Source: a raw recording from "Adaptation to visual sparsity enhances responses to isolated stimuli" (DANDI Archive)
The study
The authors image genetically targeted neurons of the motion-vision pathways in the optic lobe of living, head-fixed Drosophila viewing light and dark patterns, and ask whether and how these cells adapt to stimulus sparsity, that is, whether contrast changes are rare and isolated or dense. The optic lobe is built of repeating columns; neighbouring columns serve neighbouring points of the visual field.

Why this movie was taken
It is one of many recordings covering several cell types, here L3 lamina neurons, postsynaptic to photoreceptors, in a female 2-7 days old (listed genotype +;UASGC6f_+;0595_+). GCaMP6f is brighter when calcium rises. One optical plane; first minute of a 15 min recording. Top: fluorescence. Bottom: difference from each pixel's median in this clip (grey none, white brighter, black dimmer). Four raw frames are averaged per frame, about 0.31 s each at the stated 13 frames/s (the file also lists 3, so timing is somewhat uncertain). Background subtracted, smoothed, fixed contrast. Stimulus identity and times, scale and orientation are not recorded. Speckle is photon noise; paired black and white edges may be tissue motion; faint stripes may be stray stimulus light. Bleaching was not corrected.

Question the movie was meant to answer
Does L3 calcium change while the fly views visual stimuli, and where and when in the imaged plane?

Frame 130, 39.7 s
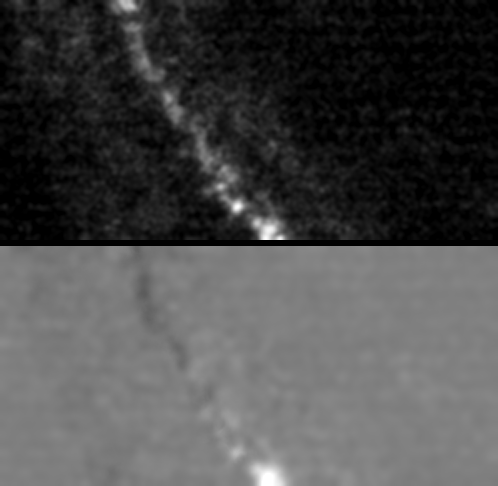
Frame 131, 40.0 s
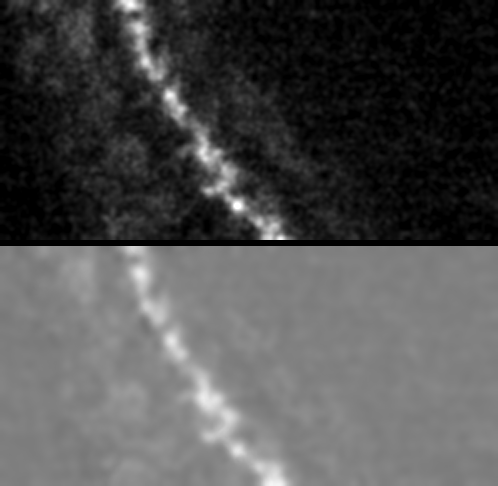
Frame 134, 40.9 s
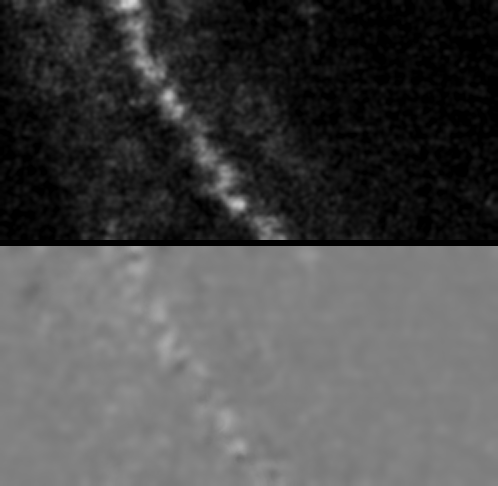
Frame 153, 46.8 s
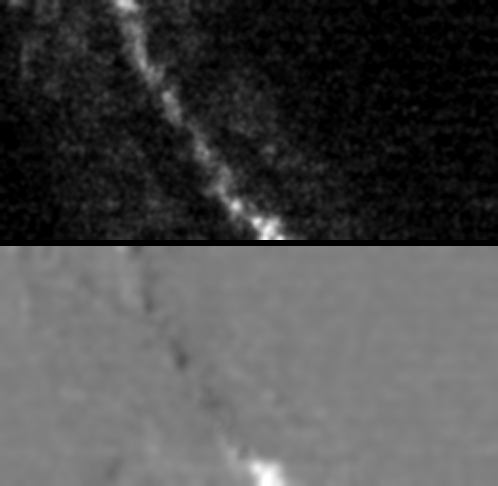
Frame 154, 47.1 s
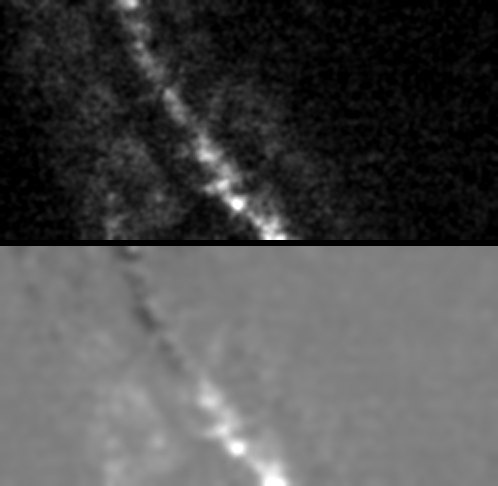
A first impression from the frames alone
Terminals ahead of the wave lose calcium just before it reaches them. The opposite half is near its clip median at 39.1 s, darkens at 39.7 s, then jumps well above median at 40.0 s. It is near median at 45.8 s, distinctly below at 47.1 s, then rises at 47.4 s. Before the fourth wave the opposite half deepens from 55.7 to 56.0 s, then rises from 56.3 s. While that half is bright at 56.6 s, the compact swelling is darker than at 55.7 s, and it rises at 56.9 s. The dip therefore occurs ahead of fronts moving in both directions. In published work the lamina shows lateral antagonism, so darkened columns could drive inhibition of columns ahead of them. A bright band ahead of the dark feature would give the same dip through extra histamine release. The movie cannot separate these. Slight movement, shown by paired edges at 46.8 s, may add to it.

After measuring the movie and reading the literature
Brief dimming before some visual calcium waves
In one fly's L3 visual neurons, calcium dipped beyond background variation before two of four sweeping waves; brightening of the screen is the likely cause for one of them, while the cause of the other is untested.

L3 neurons are OFF cells: light lowers and darkness raises their activity (PMC8967382). The first reader saw terminals dim before a calcium wave reached them and named two causes that the movie could not separate, lateral inhibition and a leading bright band.

The dimming exceeds the range of 27 quiet frames before two of four waves. Before wave 4 the lower half fell 18% and 17% at frames 184 and 185. Before wave 3 the upper half fell 15%, in one frame. Wave 2's 9.6% is within the quiet range and wave 1 has no dip. Aligned to each segment's own rise, only wave 4 is clearly negative; registration changes little and the dip sits on the terminals. Frame averaging cannot make a dip, though it hides order below 0.31 s. "Ahead of each wave" is too wide a claim. Wave 4's dip also started in both halves together at frame 183.

The deciding test, the stimulus log, is missing. A substitute is a Tm3 movie, ON cells in another fly. Its seven flashes match this movie's stray light at zero lag, and its four later events match the four waves, with L3 following by two to three frames. Shared stimulus timing is inferred from this. If so, light was rising somewhere on the screen before the waves.

Whether that light explains the dips differs by half. The lower half dimmed in 7 of 7 flashes, by 20-33%, and was more than 5% low in 10 of 11 Tm3-raised frames before wave 4. For that dip an ordinary light response is likely, about 70%. The upper half was negative in only 5 of 7 flashes, at most -9.3%, and did not follow Tm3 or stray light in 69 wave-free frames (r 0.12). The light account therefore fails its test for waves 2 and 3, whose dips lie there. Further points against it: wave 1 had Tm3 activity without a dip, and this movie's own stray light was at quiet level at frames 183 and 184. The two flies' halves lead in opposite order in wave 4.

Lateral inhibition, for which PMC13211874 gives a possible route, remains open at about 20%; noise could account for wave 2 and perhaps wave 3. Two other L3 movies have no isolated waves to test. The source paper was not found; its abstract does not mention the dip. What is seen is a dip before two of four waves in one fly. Its cause is untested, though for wave 4 the known response to light is probably enough.

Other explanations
1. Lateral inhibition from columns already darkened. About 20%. For: in waves 3 and 4 the dipping terminals had not yet been reached, in opposite directions; light fails to account for the upper half. Against: absent before wave 1, one frame or marginal in waves 2-3, and wave 4's dip begins in both halves together at 183, before the front. Untested: no isolated dark bar.
2. Noise or choice of baseline. About 20% overall: about 40% for wave 2, 25% for wave 3, 5% for wave 4. Wave 3 follows frames about 10% above baseline.
3. Tissue motion. About 3%. Jitter up to 1.4 px, but dips survive registration and are ridge-centred. Movement out of the plane was not tested.
4. Processing, about 2%. Four-frame averaging cannot create a dip, but hides order below about 0.31 s, so "together at 183" may conceal a fast sequence. Per-frame background subtraction can lower a frame by a few raw units, against ridge drops of 50-95. The clip-median display makes the lower half look dark for long periods because early frames are bright; the traces do not use that median.

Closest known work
Nearest opened: PMC8967382 (passages): L3 and the other lamina monopolar cells hyperpolarise to light onset and depolarise to light offset. Same sign as wave 4's dip; no moving front or dip ahead of it. Left over: the upper-half dip before wave 3, in one event.
PMC13211874 (passages): suggests C2 may establish the inhibitory surround of several lamina and medulla neurons, citing Freifeld 2013. Same idea as the lateral rival; not shown in L3 in the passages read.
PMC8371135 (passages): Tm9, which receives L3 input, falls to bright bars and rises to dark bars. Same sign, downstream cell.
PMC11450186 (passages): Dm12 pools L3 and inhibits Tm9; inhibition onto L3 not shown.
Freifeld et al. 2013 was searched by title, not found in the open set and not opened.

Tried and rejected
Shift-permutation null: windows ran into other waves, not used. Diagonal stripe amplitude as brightness monitor: too noisy; the stripes only mark an epoch from about frame 70 to 189. Second-epoch stray light of the two L3/Tm3 movies against each other: low and flat (0.14-0.33 for lags -6 to +2), so common timing rests on the flashes and four events. Light as sole cause of all dips: rejected for want of an upper-half light response. My first report gave light about 80%; lowered.

